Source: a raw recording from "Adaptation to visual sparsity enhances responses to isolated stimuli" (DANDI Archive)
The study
The authors image genetically targeted neurons of the motion-vision pathways in the optic lobe of living, head-fixed Drosophila viewing light and dark patterns. They ask whether and how these neurons adapt to stimulus sparsity, that is, whether contrast changes are rare and isolated or dense.

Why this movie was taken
It is one of many recordings across ON- and OFF-pathway cell types, not chosen for what it shows, so it may be uneventful. Tm3 neurons (ON-pathway medulla cells) express GCaMP6f (brighter = more calcium; listed genotype +;UASGC6f_+;Tm3_+) in a female aged 2-7 days. One optic-lobe plane. Top: fluorescence, background-subtracted. Bottom: change from each pixel's median in this clip (grey none, white brighter, black dimmer). This is the first minute (0-59.69 s) of 15 min: 195 frames, each averaging 4 raw frames, about 0.31 s apart at the stated 13 frames/s (the file also lists 3). Which stimuli were given, and when, is not recorded; nor is the scale. Both panels are smoothed, with fixed contrast. Speckle is photon noise; paired black and white edges may be tissue motion; faint stripes may be stray stimulus light. No motion or bleaching correction was added to the authors' own motion correction. The picture may be rotated or mirrored.

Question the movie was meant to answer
Does Tm3 calcium signal change during this minute and, if so, where, when and in which direction?

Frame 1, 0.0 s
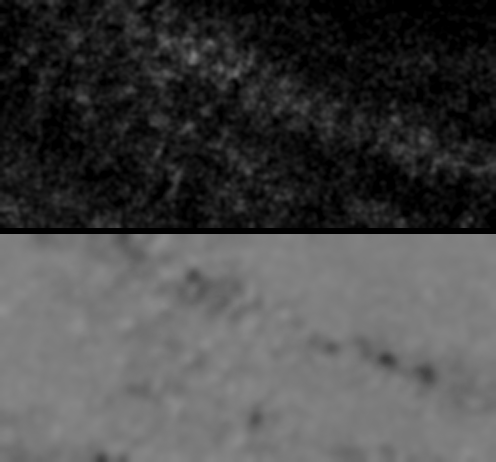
Tm3 neurons are columnar relay cells repeated across the medulla, each sampling a small patch of visual space. In other work, photoreceptors respond to light by releasing histamine, which hyperpolarizes L1. L1 then releases less inhibitory glutamate, which acts through GluClα channels, and GABAergic inhibition also helps shape the ON response (PMC6845231), so Tm3 depolarizes to brightening. Its calcium rises, and its probably cholinergic terminals supply ON-pathway circuits, including the dendrites of direction-selective T4 cells in the deep medulla (PMC5435463). GCaMP6f reports that calcium with a lag of tenths of a second. The study asks whether such cells change their responsiveness when contrast changes are rare rather than dense.

At the start, Tm3 calcium appears low. The whole band, a patchy oblique strip that is probably one medulla layer where many Tm3 arbors or terminals align, gives only weak fluorescence, roughly a quarter to a half below its own median for this minute. Thin slanted segments beside it may be neurites running between layers. Two or three compact spots in one stretch of the band are the deepest dips. The fine pattern of arbors in that stretch and in mid-band also differs from its usual pattern in this clip, so those spots more likely reflect a slightly different focal plane than locally suppressed calcium. With stimulus timing unknown, the general low level could be rest or darkness.

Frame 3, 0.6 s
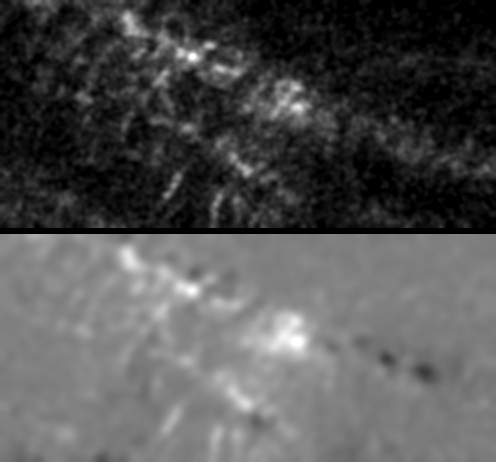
Calcium rises rapidly in a subset of Tm3 neurons, the first clear activity in this clip. Within 0.3 s GCaMP6f brightens along one stretch of the band, in a second, fainter row running parallel to it, and in thin neurites near that row. By 0.6 s the strongest sites have climbed further, especially a compact cluster in the band, while some weaker surrounding signal has already receded. The two rows are probably two medulla layers where the same columns arborize, so calcium would be entering at several levels of each depolarized cell, including its output sites.

The rest of the band barely changes, so the response is spatially restricted, as expected if local brightening drove only some columns. Light at the start of scanning could also contribute. Increases far outweigh decreases, arguing against tissue shift as the main cause. The compact dips persist unchanged beside active tissue, as expected if they are set by focus or position rather than by calcium.

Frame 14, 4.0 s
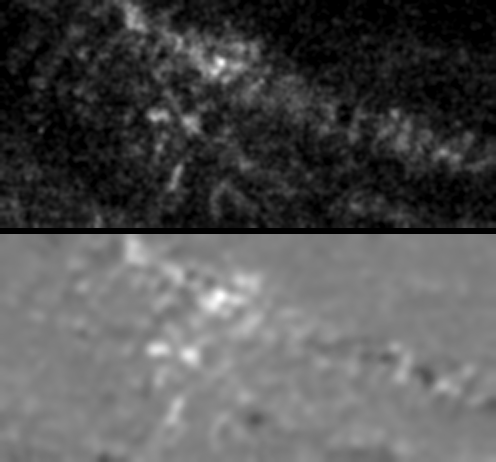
Tm3 activity has passed from one set of columns to another: the first response died away and a new one began elsewhere in the band. The strongest cluster at 0.6 s lost calcium gradually over about 2 to 3 s, longer than GCaMP6f's own decay usually needs, so those cells probably kept receiving some drive or cleared calcium slowly.

Meanwhile a neighbouring stretch flared at about 2.5 s, faded almost to its median by 3.4 s, then rose sharply by 4.0 s with the band's nearer end and a thin neurite. Two compact spots in the second row rose at both times, which supports my guess that the two rows are layers shared by the same columns.

The earlier cluster now stays near its median, so this is not a global brightness change. Changing local light would explain it, though the stimulus is unknown. The farther stretch also brightens modestly, but its paired edges suggest some tissue shift there.

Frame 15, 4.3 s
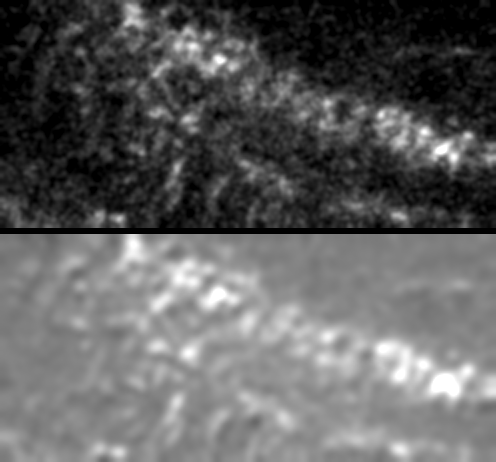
Tm3 fluorescence now rises along nearly the whole band, but the tissue moves in the same 0.3 s, so calcium and position change together. The farther stretch overtakes the nearer one to become the strongest site, the intervening stretch rises too, and the nearer stretch stays active with adjacent arbors. The fainter parallel row brightens opposite the farther stretch, as do several neurites. The two compact spots in that row that led at 4.0 s have already eased slightly.

The tissue has slid by roughly a fifth of the band's thickness since the start. More tellingly, the fine pattern of arbors in mid-band and the farther stretch switches to a different arrangement, and the compact dips seen there since 0.0 s vanish. A sideways slide alone would carry the pattern along unchanged, so a new depth has probably come into focus. Increases vastly outnumber decreases, which rules out sideways shift as the whole cause but not refocusing.

Part of the brightening is probably real ON drive, because the nearer columns were already responding at 4.0 s. How far activity truly spread, and whether the nearer columns really led, cannot be told here.

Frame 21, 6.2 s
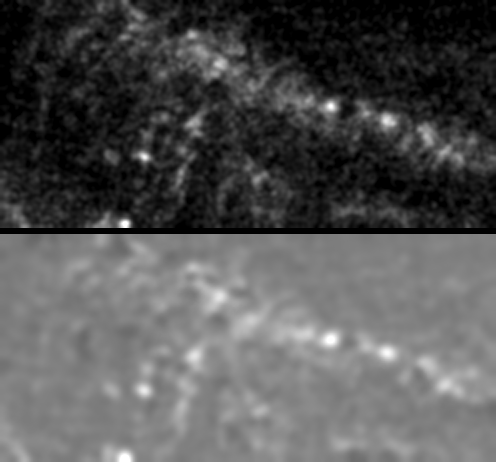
The broad Tm3 response subsides at different rates along the medulla. The farther stretch, strongest at 4.3 s, loses much of its calcium signal within about 0.6 s. The nearer stretch holds on longer, with a slight recovery around 5.2 s, then fades toward its median by 6.2 s. Recordings elsewhere describe Tm3 as responding transiently to brightening, so drive to the farther columns probably ended early while the indicator's decay shaped the rest. The nearer columns may have received some further input, but the stimulus is unknown.

Several compact sites do not follow this decline. Two in the middle of the band, one among the neurites and one in the parallel row stand out by 4.6 to 4.9 s and mostly remain above median at 6.2 s. These could be varicosities or terminals that keep calcium longer. However, their near-simultaneous sharpening at scattered places also fits a small focus shift, which would make part of the farther stretch's initial drop optical.

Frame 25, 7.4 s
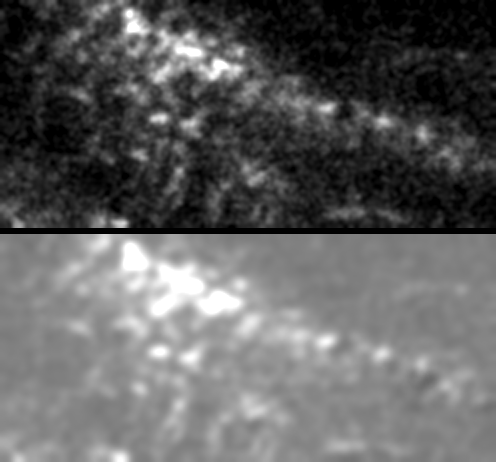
A restricted group of Tm3 columns fires up again after about a second of low activity. From 6.2 to 6.8 s the signal along the first stretch stays low to modest. The stretch of band beside the slanted neurites then begins to rise at 7.1 s and climbs steeply by 7.4 s to well over twice its median, with several neighbouring clusters becoming the strongest sites. Compact sites between the band and the neurites, and the neurites themselves, brighten too, again consistent with calcium entering columns at several levels.

Mid-band joins in the same step, rising clearly but less strongly, whereas the far stretch changes little, unlike the band-wide brightening at 4.3 s. Brightening over the visual patch these columns sample is the likeliest cause, though the stimulus is unknown. The fast, large rise shows these cells can still respond strongly, but says nothing yet about adaptation.

The lingering compact sites have mostly dimmed, and those in mid-band have moved slightly together, which strengthens the case for small tissue movement there; such a shift is too small to explain the new response.

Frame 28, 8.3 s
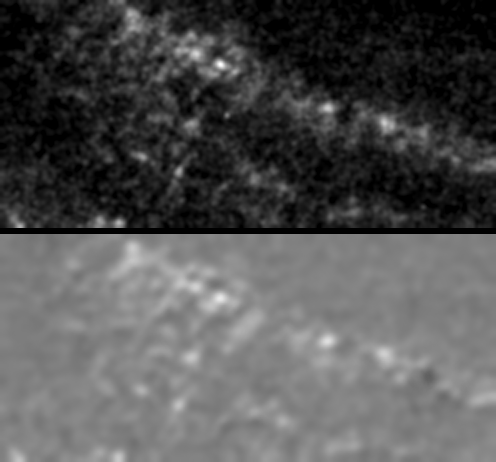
The Tm3 columns that had just fired lose their calcium signal over about a second. The clusters beside the slanted neurites lose roughly half of it in about 0.6 s, falling at every step, and keep only a modest elevation at 8.3 s, mostly in one or two compact sites. In other work GCaMP6f itself gives up calcium at roughly 1 to 5 per second (PMC5138832), so much of this decline could be the indicator, and calcium entry probably fell soon after the peak. That fits a brief ON response to local brightening better than sustained drive, and contrasts with the 2 to 3 s decline of the first response. Tm3 is likewise transient to light steps in other recordings (PMC6845231).

The mid-band arbors hold their level at 7.7 s while the first stretch is already falling, and recede by 8.0 s. This could be a passing edge, but the two stretches peak too close together to establish a direction.

Compact mid-band sites outlast the response, and a streak at the band's opposite end appears at 7.7 s and stays. A neurite and a second-row spot sharpen again at 8.3 s as overall calcium falls, which points to slight focus change at those sites.

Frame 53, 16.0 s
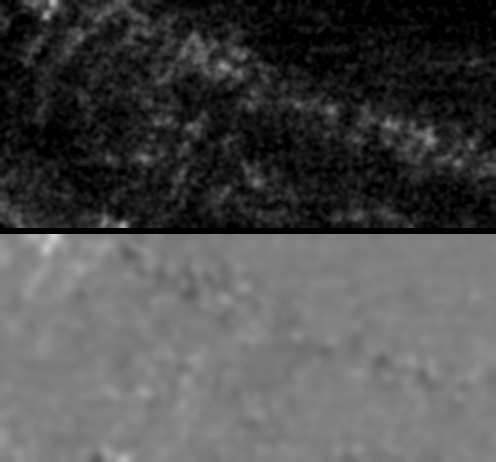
Tm3 columns settle, then activity travels along the medulla from the far stretch back toward the slanted neurites. The calcium left at 8.3 s mostly fades by 9.5 s, and only weak rises in the first stretch interrupt the quiet up to 12.6 s. At 12.9 s the far stretch jumps to more than twice its median while the stretch beside the slanted neurites barely changes. Mid-band and branched processes of the parallel row peak at 13.2 s. The end beyond the slanted neurites, with neurites there, peaks at 13.5 s, when the far stretch has already lost most of its signal. Calcium is near median by 14.8 s.

Neighbouring columns view neighbouring patches of space, so this ordered rise, crossing the band in about 0.6 to 0.7 s, fits a bright edge or bar crossing the visual field; rapid sequential flashes could mimic it. The tissue slides a little at 12.9 s, but both ends move together, which cannot produce the delay. The quick fall behind the front suggests brief drive.

At 16.0 s a compact site and thin neurites at the band's extreme end are raised while the rest is quiet. This may be local input, or a process moving into focus. Small dips in the band, some with bright partners, probably reflect resting calcium and slight movement more than active suppression.

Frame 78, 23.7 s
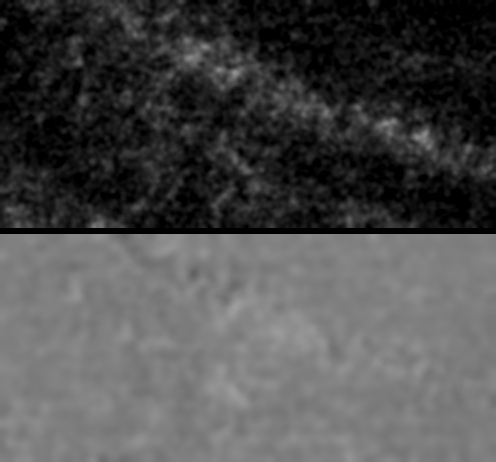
Tm3 columns respond across most of the medulla again, more weakly, and then only in small groups. The compact site and neurites raised at the band's extreme end at 16.0 s fade by 18.5 s. From about 18.8 to 19.7 s calcium is slightly up at the outermost end of the far stretch. The stretch beside the slanted neurites rises at 19.7 to 20.0 s, mid-band and processes of the parallel row beneath it climb at 20.0 s, and the inner far stretch is highest at 20.3 s, as the first stretch fades. Mid-band and the inner far stretch about double; the first stretch gains roughly half. Most of it is gone by 21.2 s.

For most of the band this order is the reverse of the wave at 12.9 to 13.5 s, which would fit light crossing the visual field the other way. The early rise at the outermost end breaks the sequence, so the direction is uncertain.

At 22.5 s a small cluster in the first stretch brightens with a thin neurite and spots in the parallel row, again suggesting that columns load calcium at more than one level, and is near median by 23.7 s, leaving a faint, diffuse mid-band rise. Paired bright and dark edges, especially at 17.2 s, indicate some tissue movement. The weaker response alone does not show adaptation, because the stimulus may have changed.

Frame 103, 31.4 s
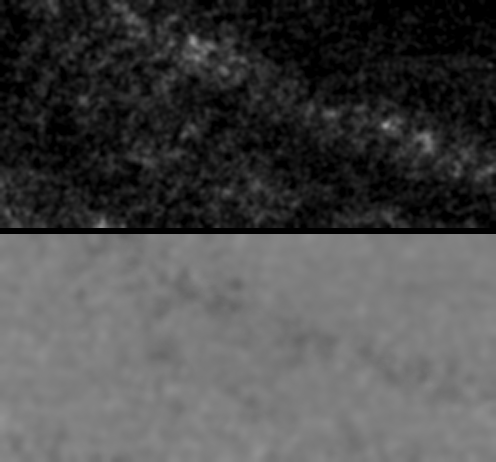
A third travelling response crosses the Tm3 columns, weak at the far end and strong in the first stretch, and calcium then settles to a low floor. The outer far stretch brightens first, by about 40% at 25.2 s. At 25.5 s the rise covers the band, and at 25.8 s the cluster beside the slanted neurites peaks, nearly doubling, together with compact spots and a short neurite toward the parallel row, so arbors at several levels load again. The order matches the wave at 12.9 to 13.5 s, far stretch to first stretch, and again fits an edge crossing the visual field. The cluster is nearly back to its median by 26.5 s, then flares again, more briefly and locally, at 27.4 s with neurite segments below it, which suggests separate local drive rather than one sustained response.

From 28.3 to 31.4 s calcium stays slightly below median along the whole band, by roughly a tenth to a fifth, with little neurite signal left. The level is flat, widespread and mostly without bright partners, so it looks like rest without ON drive more than a passing suppression, though darkness could contribute. The strong response in the first stretch shows that the weaker ones near 20 s were not a lasting loss of responsiveness there.

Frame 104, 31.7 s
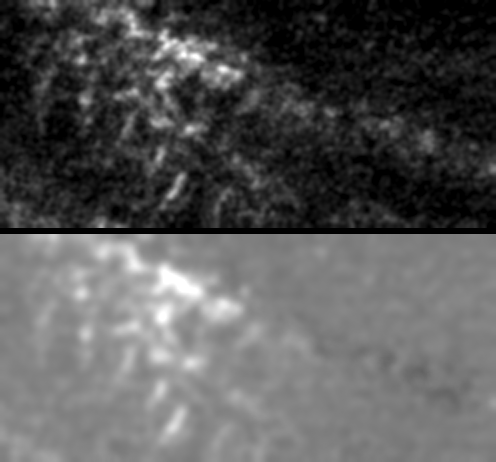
Tm3 columns in the first stretch of the medulla band fire together out of the low-calcium state. Within 0.3 s the arbors there go from slightly below their median to far above it. Compact sites beneath them, spots in the parallel row and several slanted neurites rise in the same step. Some neurite segments and spots line up from the band past the parallel row, the clearest sign so far that calcium loads along whole columnar processes, probably because depolarization spreads through the cell.

The response is large but restricted: mid-band rises only faintly, and the opposite stretch stays slightly below median. Few dark partners accompany the increases, so tissue shift cannot explain them. Abrupt local brightening is the likeliest cause. If the preceding dips reflected darkness, the step in contrast would have been larger, but the stimulus is unknown. These cells clearly remained responsive through the quiet period, though that does not test adaptation.

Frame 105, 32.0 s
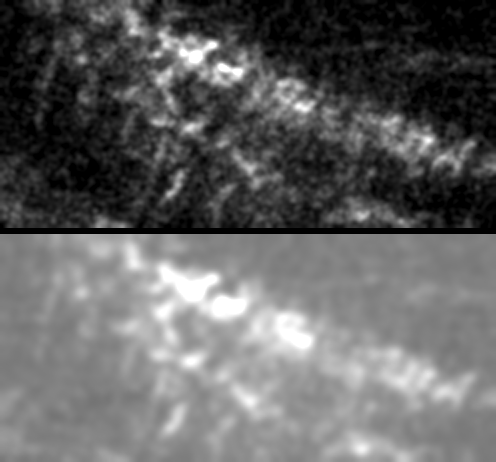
Tm3 activation sweeps on along the medulla, recruiting the columns that were silent 0.3 s earlier. Mid-band arbors climb steeply, and the opposite stretch goes from slightly below its median to moderately above it, along with processes of the parallel row on that side. The response at 31.7 s therefore looks like the leading part of a broad wave rather than the isolated local event I described.

The first stretch does not simply hold: its clusters nearest mid-band gain calcium, while arbors, slanted neurites and second-row spots toward the other end fade. Because neighbouring columns view neighbouring patches of space, this ordered rise and decline fits a bright edge crossing the visual field. It runs from the first stretch toward the far stretch, opposite to the waves at 12.9 to 13.5 and 25.2 to 25.8 s. If both are edges, they move in opposite directions, and a fixed difference in response delay along the band could not produce both orders. Separate flashes remain possible. The quick reversal of the far dips argues against bleaching as their main cause.

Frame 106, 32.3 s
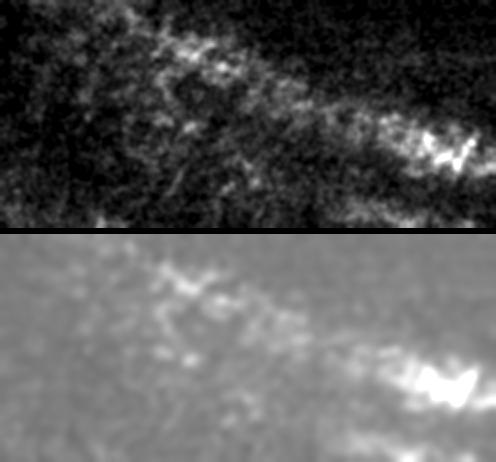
The wave of Tm3 activity reaches the medulla band's far end while the columns behind it switch off. Arbors in the opposite stretch that were only moderately active at 32.0 s climb steeply, most strongly toward their outer end, as the first stretch and mid-band lose much of their calcium signal. In the parallel row below that stretch, the strongest site also shifts outward, so two probable layers of the same columns advance together.

Over three successive frames the peak has passed from the first stretch through its mid-band side to the far end. This strengthens the case for a bright edge or bar sweeping across the visual field within about 0.6 s; rapid sequential flashes remain possible. The fall behind the front, over about one frame, fits brief ON drive, with GCaMP6f's own decay probably setting much of the remaining tail. Opposite changes in separate stretches, with almost no dips below median, argue against tissue shift.

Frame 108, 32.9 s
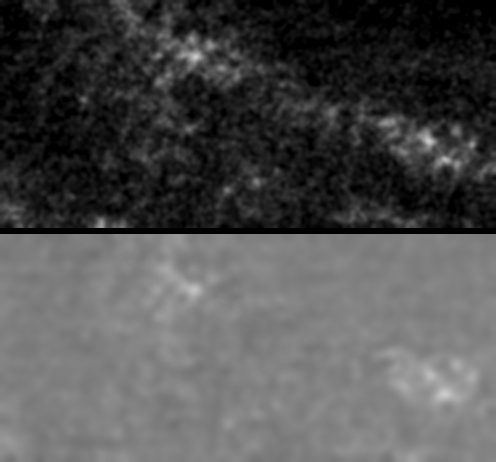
The Tm3 wave dies out: no new columns are recruited, and calcium drains from those that fired last. The far end's arbors lose much of their signal by 32.6 s and more by 32.9 s, leaving a modest elevation broken into a few compact spots. The parallel row beneath them fades in step, so both probable layers lose calcium together. Mid-band, which peaked earlier, is already close to its median by 32.6 s. That order fits a bright edge having left the visual field these columns sample. The sub-second fall suggests that calcium entry stopped soon after the peak, with GCaMP6f's decay shaping the tail.

One compact site in the first stretch breaks the order, staying raised although its neighbours fired first and have largely settled. It may clear calcium slowly or still receive some drive. The band returns to near its median without the widespread dips seen before the wave, so there is no clear sign of suppression after the response yet.

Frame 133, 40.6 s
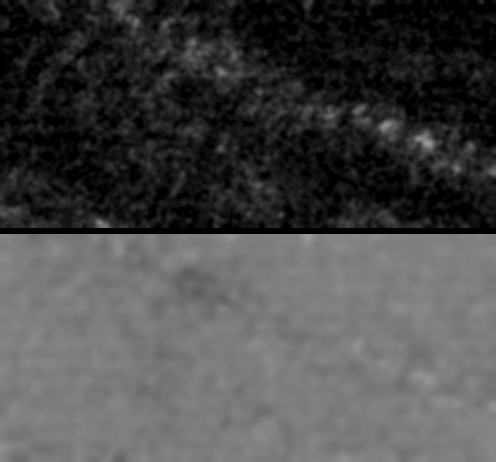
Tm3 columns return to a low floor after the wave, then a new wave runs from the far stretch back to the first. From 33.8 to 36.9 s most of the band sits slightly below its median. The level stays flat for about three seconds and equals the floor before the last wave, so it looks like true rest more than a rebound suppression.

At 37.2 s the outer far stretch more than doubles while the rest of the band is still quiet. By 37.5 s the rise fills the far stretch and mid-band, with the parallel row beneath them. At 37.8 s the first stretch, its compact sites and slanted neurites peak while the far end is already falling. The front crosses the band in about 0.7 s, in the reverse order of the wave at 31.7 to 32.3 s and much like the one at 12.9 to 13.5 s. An edge crossing the visual field the other way explains this better than unequal delays fixed to each column. By 38.8 s calcium is close to median.

The first stretch then dips again to 40.6 s while compact far-end sites stay slightly raised. This could reflect locally different input, though a small focus shift could contribute. Responsiveness clearly persists, and the size alone does not show adaptation.

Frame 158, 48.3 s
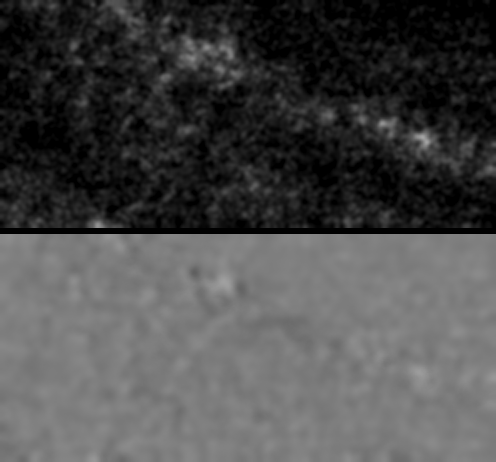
Tm3 columns stay at low calcium for several seconds, then a weaker wave starts in the first stretch and moves toward the far stretch. Through 43.7 s the first stretch sits slightly below its median, but from 41.8 s the dips have bright partners, so slight movement or refocusing is as plausible there as suppression.

At 44.3 s the arbors of the first stretch nearly double, together with compact sites beneath them, spots in the parallel row and slanted neurites, so the columns again load at several depths, while the far stretch is barely raised. At 44.6 s the first stretch is falling and mid-band and the inner far stretch are highest, about half above median. The outer far stretch follows faintly at 44.6 to 44.9 s. This is the order of 31.7 to 32.3 s at a similar speed, so an edge moving the same way is likely, but every stretch responds less. Lower contrast or a different pattern would explain that as well as reduced responsiveness would.

By 45.5 s most of the signal is gone, suggesting brief drive, with only small sites at the band's extreme end raised at 45.8 s and a weak rise in the first stretch at about 46.5 s. Later changes are weak and patchy. A clear response this late argues against complete loss of responsiveness in these columns.

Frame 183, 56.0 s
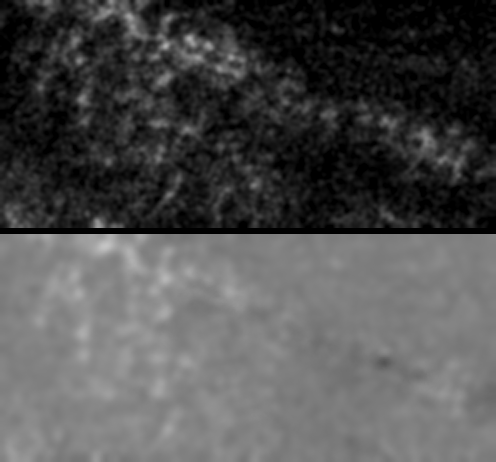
Another Tm3 wave crosses the medulla from the far stretch to the first, followed by responses in small separate groups. After weak rises in the first stretch and mid-band at 49.2 to 49.5 s, the far stretch brightens at 49.8 s. Mid-band and the inner far stretch are highest at 50.2 s, the first stretch peaks at 50.5 s as they fall, and the band's extreme end lags to 50.8 s. The order repeats the waves at 12.9, 25.2 and 37.2 s and alternates with those starting in the first stretch, which fits light crossing the visual field in opposite directions in turn. The response is moderate, a little under double the median at its strongest.

At 52.3 to 52.6 s the extreme end, the adjoining part of the first stretch and nearby neurites respond while the rest of the band is slightly low. At 53.5 s only a small group of arbors near the far stretch's outer end is active, perhaps one or a few columns; it is nearly quiet by 54.8 s. These are probably local inputs to single visual patches. Shallow dips line the rest of the band from 53.5 to 55.7 s, mostly without bright partners, which fits rest.

By 56.0 s calcium is up from the extreme end into the first stretch, down slanted neurites and parallel-row processes, which looks like renewed drive at several depths.

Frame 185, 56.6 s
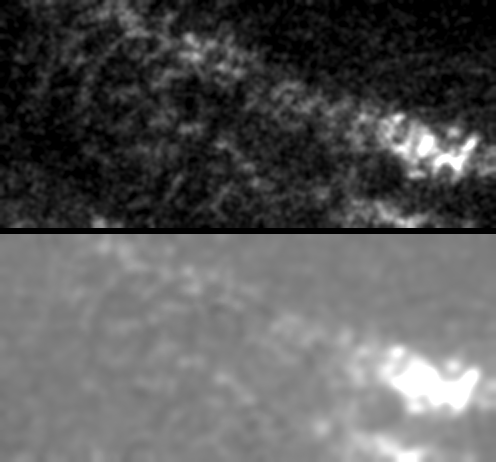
Tm3 activity spreads along the whole medulla band, then concentrates in the far stretch as the columns behind it switch off. The first stretch, modestly active at 56.0 s, gains calcium at 56.3 s. In that same step mid-band and the far stretch rise from near or slightly below their medians, along with the parallel row and several neurites. By 56.6 s the far arbors have climbed steeply, while the first stretch and mid-band have lost much of their signal. The parallel row stays active mainly beneath the far stretch and brightens there, so both probable layers of those columns load together.

This order and speed match the sweep at 31.7 to 32.3 s, about 24 s earlier, and again fit a bright edge crossing the visual field, following a wave in the opposite direction near 50 s. However, the broad middle step and weak start also allow widespread brightening followed by stronger local drive. The far columns respond at least as strongly as they did at 32.3 s, while mid-band responds about half as strongly, so any change in responsiveness is not uniform across columns.

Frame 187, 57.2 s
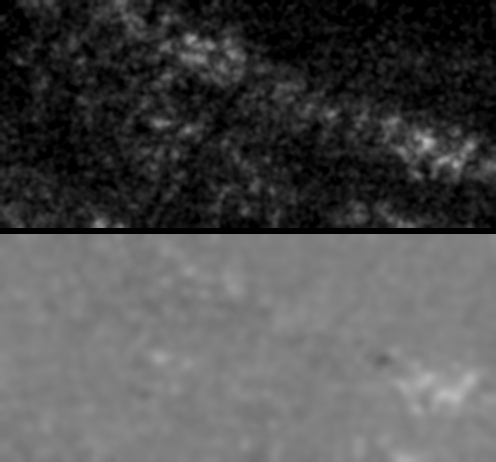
The second Tm3 wave dies out, as calcium falls fast in the far columns and no new group is recruited. The far arbors lose a large part of their signal between 56.6 and 56.9 s, then decline more gently, keeping only a modest elevation by 57.2 s. The parallel row beneath them dims over the same interval, so both probable layers again unload together. This sub-second fall resembles the one from 32.3 to 32.9 s and suggests that ON drive stopped soon after the peak, leaving GCaMP6f's decay to shape much of the tail.

Within the far stretch, the side toward mid-band reaches median first, and one compact spot there dips slightly below it, while the outer arbors stay raised. That fits an edge leaving outward, although the outer arbors also started from a higher peak. The first stretch and mid-band lie near median without widespread dips, so suppression after the wave is not evident yet.

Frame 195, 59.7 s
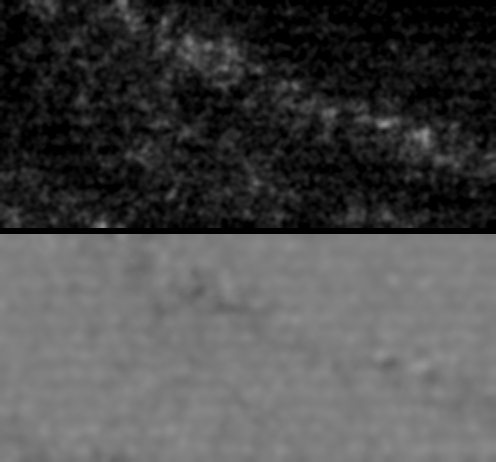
Tm3 columns finish unloading calcium and settle into the low state that also followed the first wave. The far arbors keep only a faint, diffuse elevation at 57.5 s and are near median by 58.2 s. Shallow dips appear by then along mid-band and the edge of the first stretch, and reach the far stretch by 58.8 s, so the columns that fired last also go low last. The dips, absent at 57.2 s, persist at 59.4 s mostly without bright partners. They reach about the level that lay between earlier waves, so they probably mark rest without ON drive, though darkness could contribute. By 59.7 s they have eased, and paired edges in the far stretch suggest slight movement there.

Only a weak rise in the first stretch at 57.5 s, then in neurites near the band's extreme end at 58.2 s, interrupts this quiet.

Over the minute, Tm3 calcium changed mainly through brief waves about 6 s apart that crossed the columns in one direction and then the other, with smaller local responses and a flat floor between them. The two waves near 32 and 56 s, alike in order and shape, differed in size only in some columns, and strong responses recurred to the end, but without stimulus timing they cannot reveal adaptation.

